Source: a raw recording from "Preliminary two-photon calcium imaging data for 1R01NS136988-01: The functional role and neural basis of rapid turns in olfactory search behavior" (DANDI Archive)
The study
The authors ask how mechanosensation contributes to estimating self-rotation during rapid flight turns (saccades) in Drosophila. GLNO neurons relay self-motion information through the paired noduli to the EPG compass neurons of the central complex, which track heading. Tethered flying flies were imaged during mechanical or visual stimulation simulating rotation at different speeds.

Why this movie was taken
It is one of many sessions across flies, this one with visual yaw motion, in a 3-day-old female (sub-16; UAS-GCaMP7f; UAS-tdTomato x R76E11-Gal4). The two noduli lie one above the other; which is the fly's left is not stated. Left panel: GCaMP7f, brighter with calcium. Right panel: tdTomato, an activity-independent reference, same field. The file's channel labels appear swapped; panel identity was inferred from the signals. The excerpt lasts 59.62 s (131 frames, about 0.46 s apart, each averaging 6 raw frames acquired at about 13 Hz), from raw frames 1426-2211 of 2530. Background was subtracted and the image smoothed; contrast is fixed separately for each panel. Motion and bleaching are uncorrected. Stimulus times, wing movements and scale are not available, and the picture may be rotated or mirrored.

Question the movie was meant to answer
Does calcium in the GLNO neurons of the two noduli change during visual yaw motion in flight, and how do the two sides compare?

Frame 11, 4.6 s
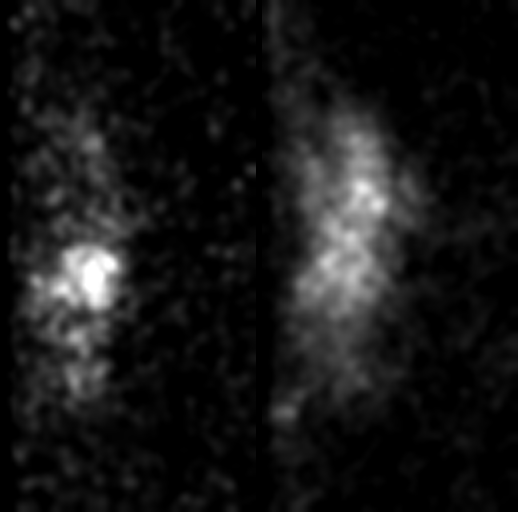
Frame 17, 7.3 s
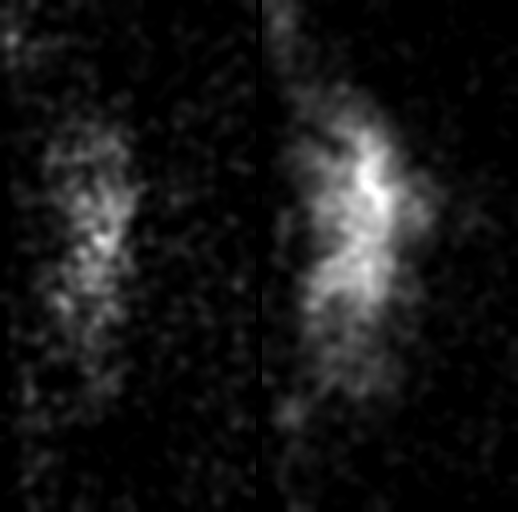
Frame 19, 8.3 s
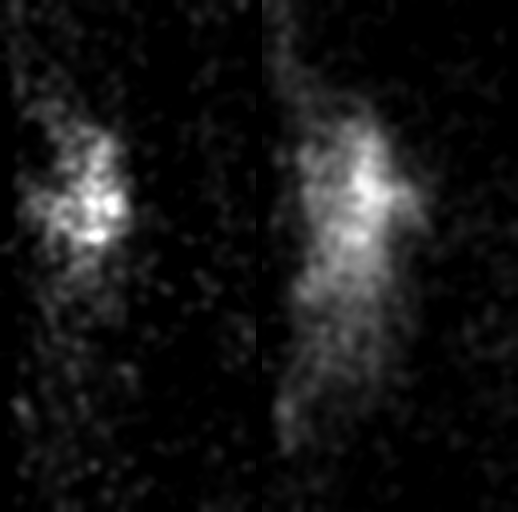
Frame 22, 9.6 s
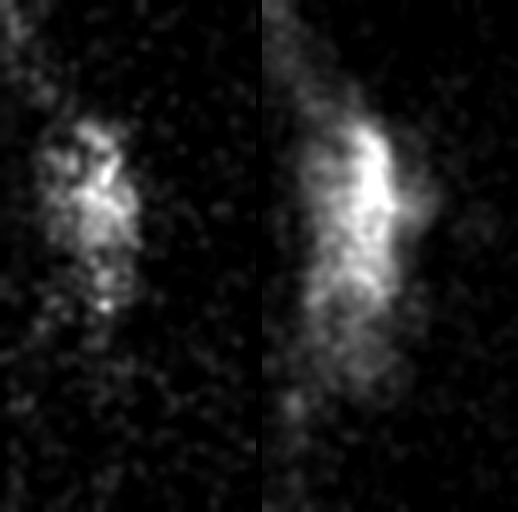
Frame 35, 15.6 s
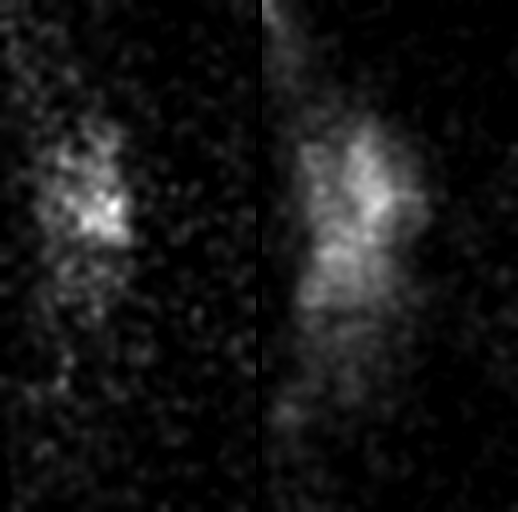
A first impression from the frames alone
A recurring cycle of about 12 s may underlie the apparently irregular alternation. The notes stress irregular timing and used it against a regular stimulus, but the main handovers recur at fairly even intervals. Main lower-side onsets fall near 4.1, 17.0, 29.4, 39.9 and 53.2 s (intervals about 12.8, 12.4, 10.5, 13.3 s). Main upper-side onsets fall near 7.8, 21.1, 32.6, 45.4 and 56.9 s (about 13.3, 11.5, 12.8, 11.5 s). Both sets average about 12.3 s, although the two means are not independent because the sides alternate. The lower episode begins 3 to 5.5 s before the upper one in each cycle. The weak exchange at 26.6-28.4 s is the exception and was left out when choosing main onsets, so the pattern is post hoc and rests on four intervals per side. Inference: either repeating visual yaw drives the alternation, or the fly or circuit has a slow turn-switching rhythm. The first would bring the movie much closer to answering its question.

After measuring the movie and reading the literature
Fly brain sides swap on a shared 12.5-second cycle
In one clip from each of four flies shown visual rotation, calcium in the two noduli alternated on a cycle of about 12.5 s, which suggests a repeating stimulus rather than each fly's own rhythm, but a second visual clip from one of these flies lacked the cycle and no stimulus log was available.

Not tested: what causes the cycle. No stimulus times or wing record accompany the movies, and the session-phase test that could have helped came out non-significant once image flips were allowed (p=0.099).

GLNO neurons are thought to feed self-rotation signals through the noduli to neurons that move the fly's compass. The first reader saw that the seemingly irregular swapping of calcium between the noduli returns about every 12 s. The cycle is there. With every handover kept, including the weak exchange near 27 s, the side difference has autocorrelation 0.56 at 12.4 s. Shuffled episodes reach this at some lag of 4-25 s in 0.5% of cases. The result holds at four episode thresholds and against autoregressive surrogates. Fewer than five cycles fit in the excerpt, so this clip alone is modest evidence.

Taking 12.5 s from this clip, I found it in 3 of 5 other movies: one visual-yaw session from each of three other flies, all p<=0.0015. In total 4 of 5 visual clips show it. The exception matters: the same fly's other visual session has no significant cycle, although one as strong as in session 157 would have been detected with power 0.98. Its strongest component is at 4.2 s. The probably mechanosensory clip is also negative, but is one clip of another fly.

Best periods in the four flies lie between 12.3 and 12.7 s. Shuffled episodes fall in that band in 3-5% of cases for each of the other three flies, so agreement by chance is unlikely. Their frame rate differs from the main clip's, which argues against a frame-count or averaging artefact. Background and common brightness carry little of the cycle at 12.5 s. In the main clip the reference channel carries some of it, probably through bleed-through and motion; motion at 12.5 s is small in the other three flies.

My inference is a repeating visual programme that biases the active side for part of each cycle (about 75%). Consistent with this, some phases have the same side on in every cycle more often than in shuffles, in all four positive clips. An intrinsic, state-dependent rhythm stays possible (about 15%), because of the negative session and the missing phase lock.

The record gives no trial timing. The nearest paper opened reports flip-flopping P-EN activity in the noduli of walking flies as they turn. R76E11 labels nodulus-1 neurons, and GLNO neurons provide input to PEN neurons. What remains new is GLNO alternation in flight with a shared period. If the stimulus log shows a 12.5 s programme, the result is expected. The log and full recordings would settle it.

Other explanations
1. Intrinsic slow turn-switching rhythm of fly or circuit: about 15%. For: absent in the same fly's other session, so it may depend on state; phase locking to a common session clock not established. Against: near-identical period in four flies. 
2. Chance regularity with post hoc choice of onsets: about 6%. For: fewer than five cycles per clip; negative 149. Against: all transitions kept, and 12.5 s fixed in advance recurs in three other flies. 
3. Imaging, motion or focus artefact: about 4%. For: the main clip's reference shift and reference ratio carry some of the cycle; r(D, vertical shift) is 0.64 in the main clip and 0.68 in 157. Against: opposite changes in adjacent noduli; motion R2 at 12.5 s at most 0.06 in the three other flies; background R2 at most 0.013 in the four positive clips. 
4. A 4.15 s sub-clock: transition phases not significant in any movie. In 149, sine fits at 4.17 s (p=0.004) and 8.33 s (p=0.048) exceed shuffles; these equal 25/6 and 25/3 s but were chosen afterwards, and 25 s itself is not significant (p=0.23).

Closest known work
Nearest: PMC5440168 (passages opened). P-EN calcium in the paired noduli of flies walking in darkness flip-flops with turn direction. Same: antiphase nodulus activity. Differs: P-EN not GLNO, walking not flight, self-generated turns, no fixed cycle in the passages read. Left as new: GLNO alternation in flight, with a shared period near 12.5 s; its cause is untested. 
PMC6283239 (passages opened): R76E11 labels LAL-gall-NO1 neurons with boutons in the ipsilateral nodulus; anatomy. 
PMC9477501 (passages opened): GLNO neurons provide input to PEN neurons; connectome. 
PMC10614863 (passages opened): predicted optic-flow tuning of lobula plate neurons, some with LAL outputs; no GLNO recordings in the passages read. 
PMC10175609 (abstract opening only, checks, not opened): optic flow in the locust compass network.

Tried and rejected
Duplicated frames and saturation: none or negligible. Background light at 12.5 s: R2 0.001-0.013 in the positive clips. Common signal: R2 at 12.5 s 0.006-0.054 in the positive clips, so the cycle is in the side difference, although the main clip's mean-normalised common signal has autocorrelation 0.34 at 12.4 s. 4.15 s transition clock: not significant. Shared session phase: not established. The flip-free match of 148 with 149 (p=0.004) is not used: two clips with a period scan and a flip can be aligned too easily, and 149 has no significant 12.5 s component. 
Could processing produce the cycle? Averaging six raw frames (0.38-0.46 s) and 1.2 px smoothing are too short to make a 12.5 s alternation, and two different frame rates give the same period. Collapsing or projection cannot be judged from the files. The excerpt of about 60 s could exaggerate regularity, because under five cycles fit; the rest of each recording was not available.

